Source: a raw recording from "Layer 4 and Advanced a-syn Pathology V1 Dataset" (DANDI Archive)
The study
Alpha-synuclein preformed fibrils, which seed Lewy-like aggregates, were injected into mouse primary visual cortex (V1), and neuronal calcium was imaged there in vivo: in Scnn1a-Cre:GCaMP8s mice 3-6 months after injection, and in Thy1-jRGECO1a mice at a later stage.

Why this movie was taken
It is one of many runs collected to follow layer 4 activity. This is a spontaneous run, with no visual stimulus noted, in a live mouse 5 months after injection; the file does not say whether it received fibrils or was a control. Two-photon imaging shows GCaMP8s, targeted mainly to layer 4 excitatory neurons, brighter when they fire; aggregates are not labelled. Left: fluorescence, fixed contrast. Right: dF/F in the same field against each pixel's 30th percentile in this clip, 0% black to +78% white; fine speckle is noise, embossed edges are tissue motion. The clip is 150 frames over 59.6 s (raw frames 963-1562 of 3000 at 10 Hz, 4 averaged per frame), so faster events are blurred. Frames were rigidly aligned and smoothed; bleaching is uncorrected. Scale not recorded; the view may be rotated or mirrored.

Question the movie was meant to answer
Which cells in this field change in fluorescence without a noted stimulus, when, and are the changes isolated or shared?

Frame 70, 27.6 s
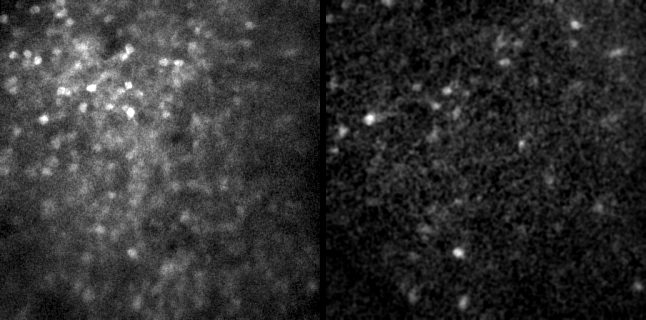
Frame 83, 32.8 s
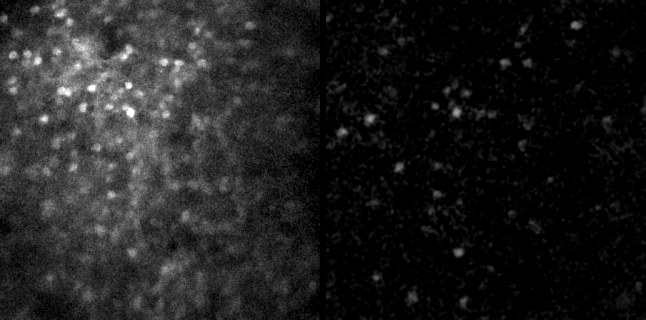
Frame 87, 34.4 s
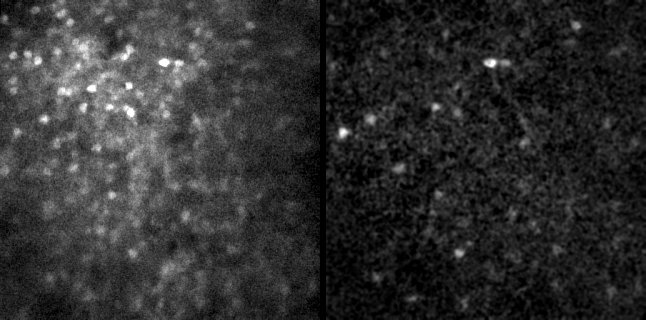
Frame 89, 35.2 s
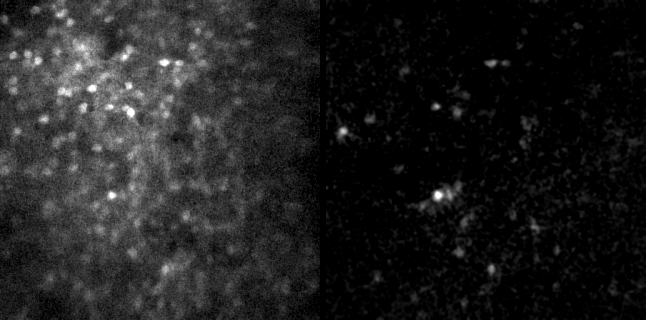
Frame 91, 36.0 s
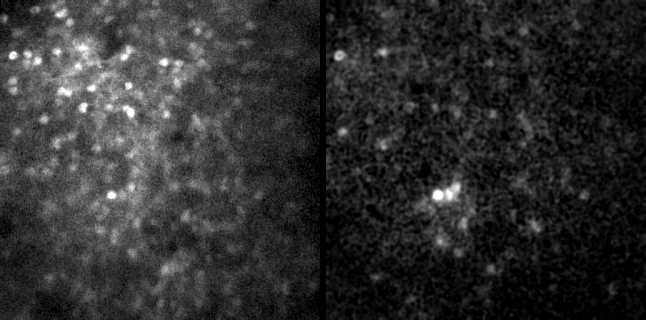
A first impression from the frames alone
A hazy local patch brightens about five seconds before a tight cluster becomes active in the same place. Seen: at 28.8 and more clearly 30.4 s a diffuse, localised rise sits just beyond the dense group with no strong soma within it. It weakens by 32.0-34.0 s. At 35.2-37.2 s a soma at its border and two immediate neighbours become very bright, again with patchy signal below them. The notes describe the patch only from 34.8 s. Known: local axons and dendrites contribute to neuropil calcium signals. Inference: a local input could be active below the level that recruits these somata and later drive them strongly. Firing neurons just above or below the plane could give the same haze.

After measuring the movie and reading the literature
Hazy glow does not foretell nearby cell firing
A faint patch of mouse visual cortex did glow about five seconds before three neighbouring cells became very bright, but one of those cells brightened with the patch, and across 77 such patches in six recordings nearby cells became active at the same time and no more often than chance seconds later.

Two tests this claim needs could not be run: the full 3000-frame recording and planes above and below are not available. So the source of the haze and any input driving it are untested.

What is seen is real but needs redescribing. Near 30 s, a small diffuse patch of layer-4-targeted visual cortex brightens beside the place where three touching neurons become very bright at 35-37 s. With somata masked and the surround subtracted it rises from 0.011±0.016 to 0.069 dF/F, falls to 0.033 and returns to 0.087 with the cluster. Drift, focus and uneven surround do not explain it. It is uncommon in this clip, and it does not weaken in pixels further from the active somata. That counts against my first emphasis on dim cells as its source, although dim cells inside it do rise too.

The border neuron of the later cluster does not follow the patch: both first rise clearly in frame 75 (a less suitable baseline that includes the cell's own decay puts it later). It stays active until the burst, and in its bouts at 18 and 45 s there was no preceding patch rise. Thus the five-second order holds for two of three cells, once.

Does haze foretell firing? In six movies, 50 of 77 haze events had a nearby cell onset within 2 s, against 23.6 by chance; 22 of 77 had one 2.4-8 s later, against 27.3±3.6. The test would find a delayed trigger in 20% of events with 80% power, but could miss one in 10%. Conversely, 0 of 15 local bursts had preceding haze in their top 5% and 2 in their top 20%; the focal burst ranks at 0.23. Only 5 of 15 bursts showed clear haze during the burst, so the synchrony is modest, and some of it may be light spread. One result favoured a lead: unfiltered best lags of about 6 s for two of the cells, which weaken or vanish after slow trends are removed.

The best reading (about 80%) is concurrent local activity in two bouts, the second recruiting more neighbours. Averaging cannot create a five-second delay, but a one-minute excerpt can make a single coincidence look meaningful.

The nearest paper opened, PMC6338468, reports striatal neuropil leading somata by about 2 s on average; V1 neuropil pooling and out-of-focus contamination are also established. Nothing established is left as new. No source paper was found. Treatment of this mouse is unknown, so nothing bears on alpha-synuclein.

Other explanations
1. A local input that is subthreshold at first and later drives the cluster (the reader's idea), about 8%. For: one sequence, two of three cells; patch and cell 2 correlate at zero lag outside frames 86-110 (r 0.45); apparent 6-s lead for cells 0 and 1. Against: the third cell is concurrent; that lead falls to r 0.24 at 8.4 s and to lag zero after high-pass filtering; 22 of 77 haze events followed against 27.3 by chance; only 2 of 15 bursts had pre-burst haze in their top 20% (3 expected), and the focal burst ranks at 0.23. Input itself is not imaged.
2. Haze entirely from defocused cells, about 10% as sole cause. For: dense labelling, diffuse texture not tied to in-plane somata. Against: nothing decisive; untestable in one plane.
3. Motion, focus, baseline or display as the whole cause, about 2%. Against: checks. Display and global brightness do exaggerate it.
4. Light spill from bright or dim in-plane cells as the main cause. Against: no decline with distance; the border cell at 0.39 at 18-20 s gave no patch rise (-0.025).

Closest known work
Nearest: PMC6338468 (opened, passages): in striatal cholinergic cells under microendoscopy, neuropil rises on average 2 s before somatic events; the authors relate it to collective spiking. Same: neuropil before soma. Differs: striatum, field-wide neuropil, averaged over events; a delayed relation at 2.4-8 s is not seen here.
PMC5519560 (opened, passages): V1 layer 2/3 neuropil pools many neurites, coherent to at least 200 µm. Differs: no small patch or lead.
PMC5823956 (opened, passages): ROI signals are contaminated by out-of-focus neurites and sometimes somata. No sequence claim.
PMC8643497 (opened, passages): more spontaneous activity and synchrony in layer 2/3 after fibrils; corrects for local neuropil. No patch result in passages read.
PMC6664352 (listing only): review of compartment signals.
Left as new: nothing established; one uncommon patch-then-two-cells sequence.

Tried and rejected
Motion, focus, duplicates, uneven surround: rejected. Spill from listed somata: tested and came out against my earlier emphasis on dim somata as the source. Forward test, 77 haze events: no delayed onsets; total delayed onsets 31 against 42.0±6.3, if anything fewer (p=0.05). Simulated power is 0.80 for a true delayed trigger in 20% of haze events and 0.38 for 10%. Reverse test, 15 bursts of 3-4 neighbours: 0 in top 5%, 2 in top 20%, 1 above 0.05 beforehand (other4, rank 0.07); haze during the burst exceeds 0.05 in 5 of 15, so that synchrony is modest. The reverse test centres the patch on a burst cell, not offset beside it as in the focal case; some bursts overlap in time, so 15 are not fully independent. Cell 0's other baseline (frames 48-66, on its own decay) does not cross 3 SD until frame 89; I prefer frames 60-69 because it is after that decay. COULD PROCESSING CAUSE IT? Four-frame averaging hides order within 0.4 s but cannot make a 5-s lag; percentile scaling and global swings alter visibility; the single plane mixes depths; a 600-of-3000-frame excerpt can make one coincidence look meaningful. Not done: full runs, adjacent planes.

